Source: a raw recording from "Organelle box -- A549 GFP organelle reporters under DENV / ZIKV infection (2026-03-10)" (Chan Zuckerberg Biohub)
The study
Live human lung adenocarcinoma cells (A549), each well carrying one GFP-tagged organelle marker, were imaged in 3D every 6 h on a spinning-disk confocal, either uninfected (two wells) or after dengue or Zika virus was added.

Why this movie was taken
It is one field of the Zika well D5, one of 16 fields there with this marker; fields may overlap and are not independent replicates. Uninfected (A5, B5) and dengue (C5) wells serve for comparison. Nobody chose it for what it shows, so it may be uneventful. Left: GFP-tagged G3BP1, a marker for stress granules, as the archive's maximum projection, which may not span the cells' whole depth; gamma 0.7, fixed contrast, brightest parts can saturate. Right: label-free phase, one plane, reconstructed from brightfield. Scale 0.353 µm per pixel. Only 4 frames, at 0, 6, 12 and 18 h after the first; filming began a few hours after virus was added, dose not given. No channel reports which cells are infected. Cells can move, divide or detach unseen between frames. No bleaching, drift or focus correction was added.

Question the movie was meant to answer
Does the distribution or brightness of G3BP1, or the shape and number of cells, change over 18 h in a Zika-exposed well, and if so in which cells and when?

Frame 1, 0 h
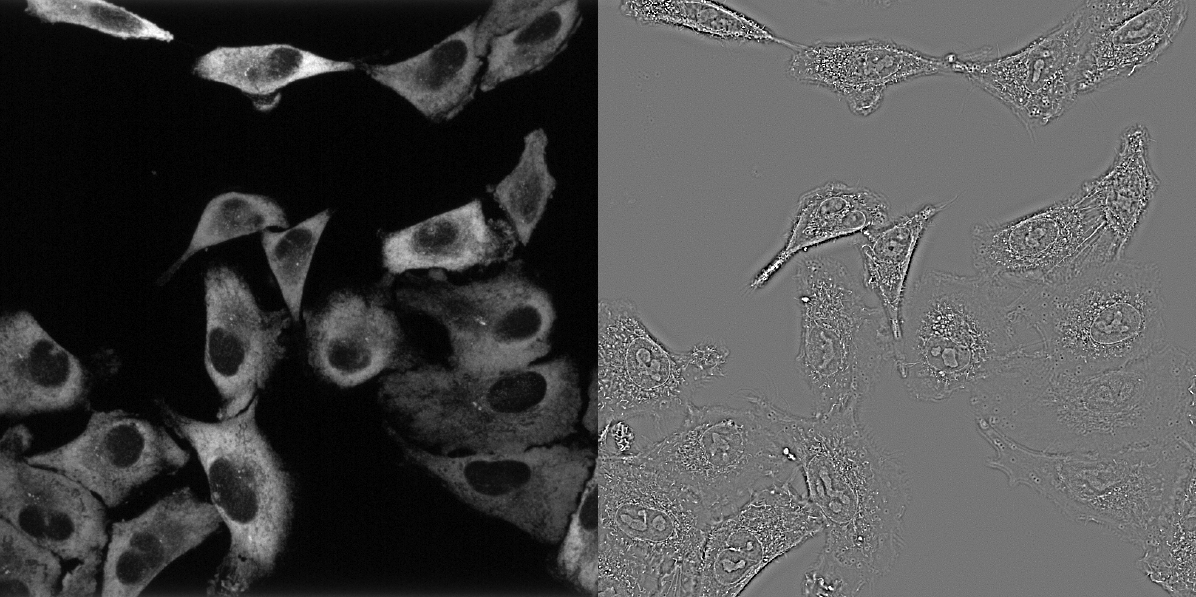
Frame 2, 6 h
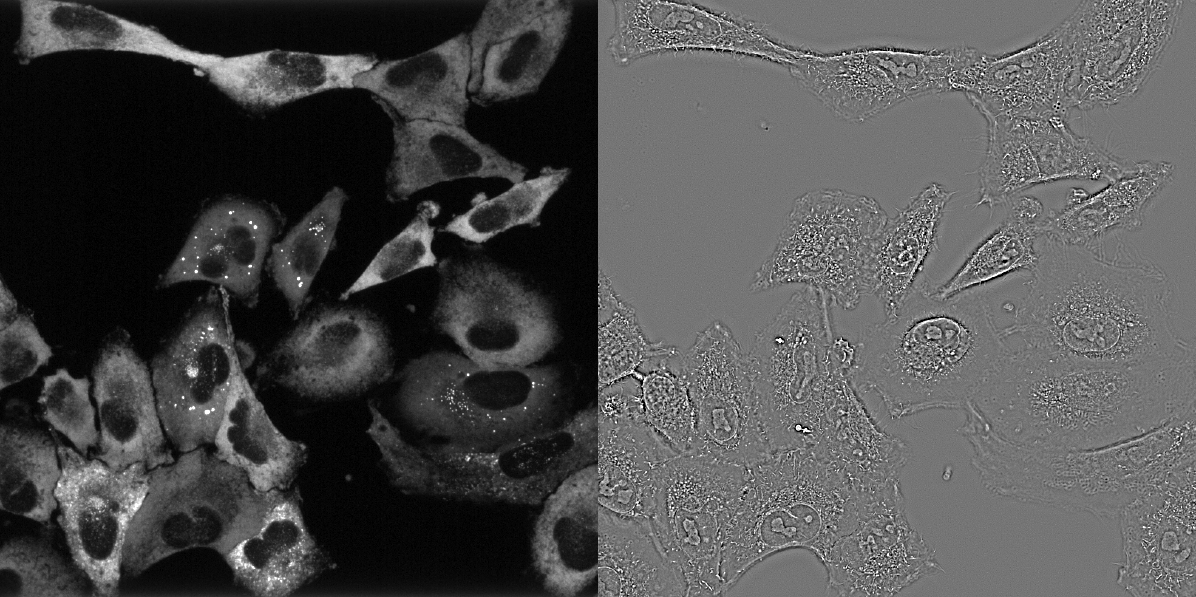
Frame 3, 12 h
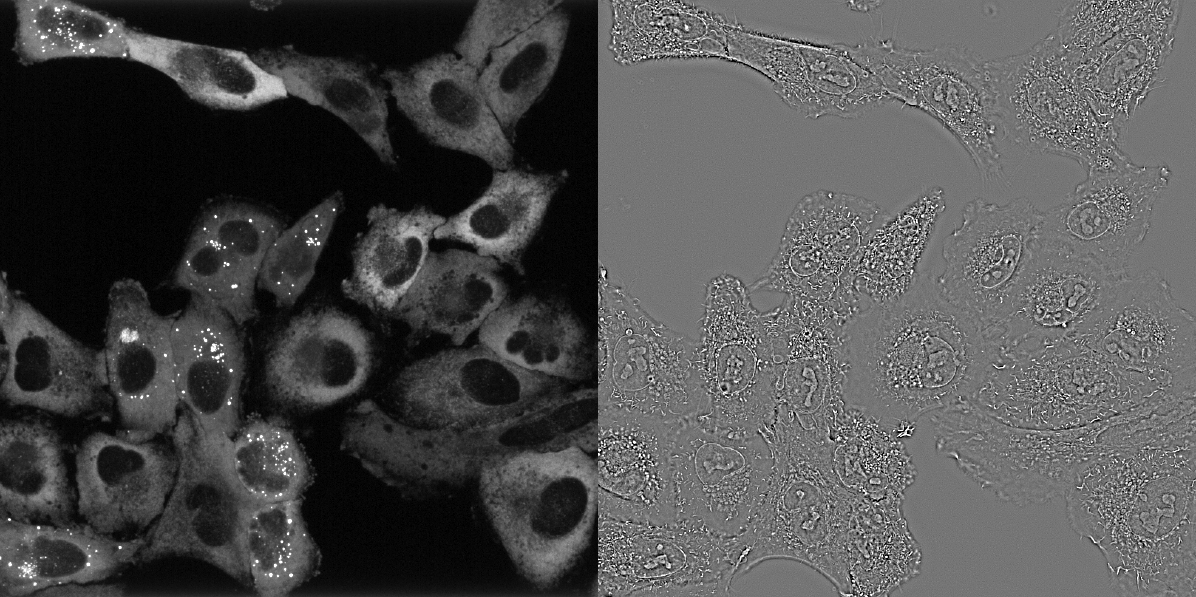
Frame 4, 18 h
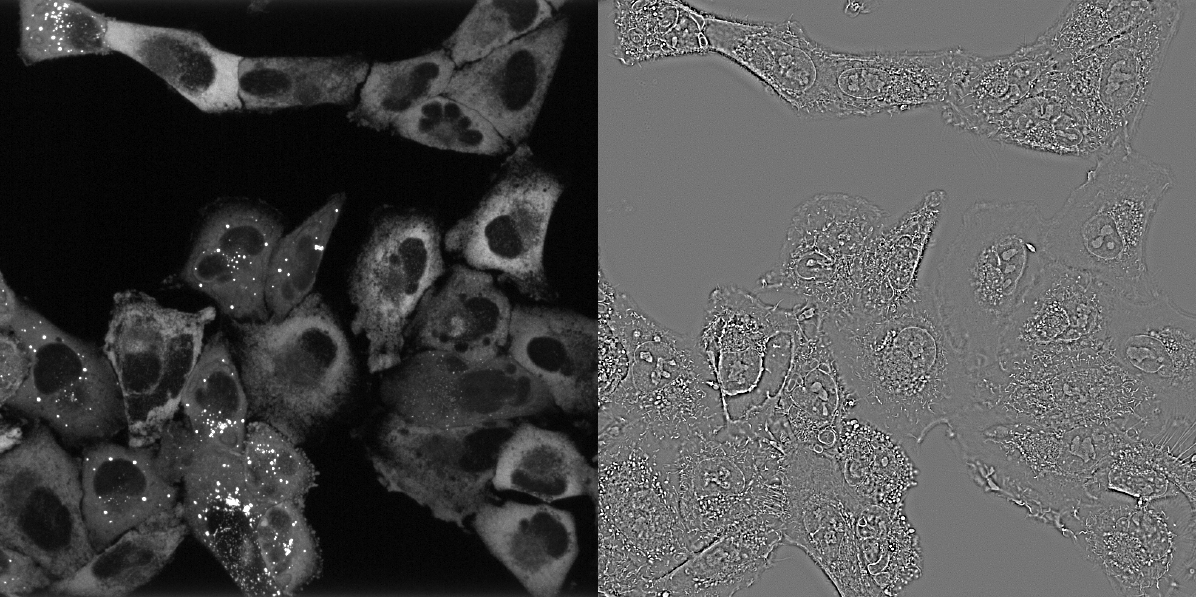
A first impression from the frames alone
A compact juxtanuclear G3BP1 mass precedes hollowing and leaves a hazy remnant. Seen: this cell goes from diffuse, to one dense mass beside the nucleus plus a few small peripheral foci, to a cell with large G3BP1-poor spaces and sharp phase edges. At 18 h a diffuse brighter patch still lies beside the nucleus, on the same side as the earlier mass, inside a thin outlined perinuclear island. Its adjoining neighbour had foci already at 6 h and still looks intact at 18 h. Inference: duration of granules does not by itself predict failure. The compact mass may mark a different, rapidly damaging state, and the haze may be that mass dissolving in place. Zika-driven ER vacuolation is one candidate for the hollowing. This is one cell.

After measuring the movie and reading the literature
Granule mass before cell hollowing: probably coincidence
One cell in a Zika-exposed well gathered a stress-granule protein into a dense clump beside its nucleus and was hollowed by large clear spaces six hours later, but at least four of six other hollowed cells showed no such clump six hours before, so the clump is not needed for hollowing and probably not its warning sign.

First, what is missing: a blind count of hollowing after compact masses and after scattered foci was not made, and 6-h gaps cannot exclude short-lived masses. No infection, ER or membrane marker exists here, so cause is untested.

The cell itself is real. At 6 h its G3BP1 is diffuse; at 12 h almost all granule material sits in one 23 µm² juxtanuclear mass; at 18 h the mass is gone and large GFP-poor spaces with sharp phase edges surround an island holding nucleus and haze. Saturation is slight. The projection may fuse a tight cluster into a mass, but cannot make dark spaces, and phase shows them too.

The inference does not hold well. The neighbour had its own compact juxtanuclear mass at 6 h (13.8 µm²); it loosened, and the cell had not hollowed by 18 h, although vesicles ring its nucleus. In three further Zika fields I found six hollowed cells. Four had no mass at 12 h; for two the parent is ambiguous. A haze brighter than the nucleus was measured in five of the six, three of them securely mass-free; the ZIKV_1 cell is nearly a copy of the target. So neither hollowing nor haze needs a preceding visible mass. In the target the haze is at the level of the rim, which suggests ordinary cytosol in an organelle-rich zone.

Evidence the other way: the haze lies within about 1.8 µm of the former mass; the target's mass was the most consolidated of 29 granule-bearing cells; a ZIKV_5 cell lost its bright foci and became mottled, and a ZIKV_13 cell with a mass appears as collapsed remnants, identity uncertain. In another ZIKV_13 cell a haze was followed by a bright mass-like patch. Most other granule-bearing cells that could be followed stayed granular and intact for 6 h. Dengue cells also formed masses at 18 h; the one uninfected field showed neither feature.

The best reading, inferred, is virus-associated vacuolation, described before as paraptosis-like and ER-derived, in a cell whose granules lay where Zika replication vesicles are reported to cluster in A549, a change linked there to delayed death. Total GFP is not reduced, against gross rupture, but vacuole and tear cannot be separated.

The record has no paper, and searches found no report of G3BP1 masses preceding hollowing. What is left as new is one cell's live sequence. All Zika fields are one well and cells were chosen by eye.

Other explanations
1. Mass marks a distinct, rapidly damaging state (about 13%). For: the target (most consolidated of 29), perhaps the ZIKV_13 cell. Against: at least 4 of 6 other hollowed cells without a preceding mass, and masses or dense clusters that persist or loosen in intact cells. It could still be true as one of two routes. 2. Haze is the mass dissolved in place (about 15% for a material contribution). For: registration within about 1.8 µm, total GFP kept. Against: haze no brighter than the rim, and haze in securely mass-free cells. 3. Spaces are tears, retraction or overlapping cells rather than vacuoles (about 15%). For: the target's lower edge and long straight phase edges look torn in one plane. Against: GFP retained, closed boundaries, multiple round spaces in other cells, small dark spaces already at 12 h in several. 4. Projection, saturation, focus or identity swap (about 5%). 2% of mass pixels saturated; hollowing is in both channels; order and nuclei favour identity. Phase SD rose from 22.5 to 30.1, which would not make GFP-free spaces. The projection may make a tight cluster look like one mass. 5. Mass is G3BP1 at the clustered viral replication zone or aggresome: untested, compatible with the main reading. Rivals overlap, so the figures need not sum to 100%.

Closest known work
Nearest opened: PMC13288479: in A549, Zika and West Nile replication vesicles cluster on one side of the nucleus in aggresome-like form, associated with delayed death; G3BP1 granules in about 30% of West Nile-infected cells at 24 h. Same: cell line, one-sided juxtanuclear zone. Differs: fixed cells; the passages read report no G3BP1 mass or hollowing; opposite in sense to the proposed damage. PMC9555206 (opened): Zika-induced vacuoles as a sign of paraptosis-like death in neural progenitors; it cites Monel et al. 2017 (PMC5470047, not opened) for massive vacuolation in Zika-infected HeLa cells, fibroblasts and astrocytes. Differs: cell type, no G3BP1 over time. PMC6613768 (opened): G3BP1 in Zika replication complexes and colocalised with envelope protein in Huh7; fixed, no fate. PMC10830107 (opened): G3BP1 condenses viral RNA including Zika; not vacuolation. PMC7708840 (not opened, abstract): Zika makes dense central ER matrices. PMC8857493 (not opened, abstract): flavivirus recruits VCP for stress-granule disassembly. Left as new: only the same-cell live sequence, mass then dispersal with hollowing, in one cell.

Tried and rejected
First automatic mass detector picked up bright cytoplasm, so its counts were not used; the second has the same fault to a lesser degree. Per-cell scoring is contaminated where a bright neighbour enters the 80-px box (e.g. ZIKV_5 280,224 and 366,232; ZIKV_1 132,194), so no rate by compactness class is claimed. In a check several hand-placed rim or void discs missed (cells B, C, D): only haze and nucleus values are used for those, and haze/rim only for target (0.93), A (1.12) and E (0.98). The ZIKV_5 cell near 345,320 shows a grey juxtanuclear zone but was not measured. On re-checking, my earlier '6 of 6 without a mass' was narrowed to at least 4 of 6. Mutual exclusion of granules and hollowing was noticed but not tested.

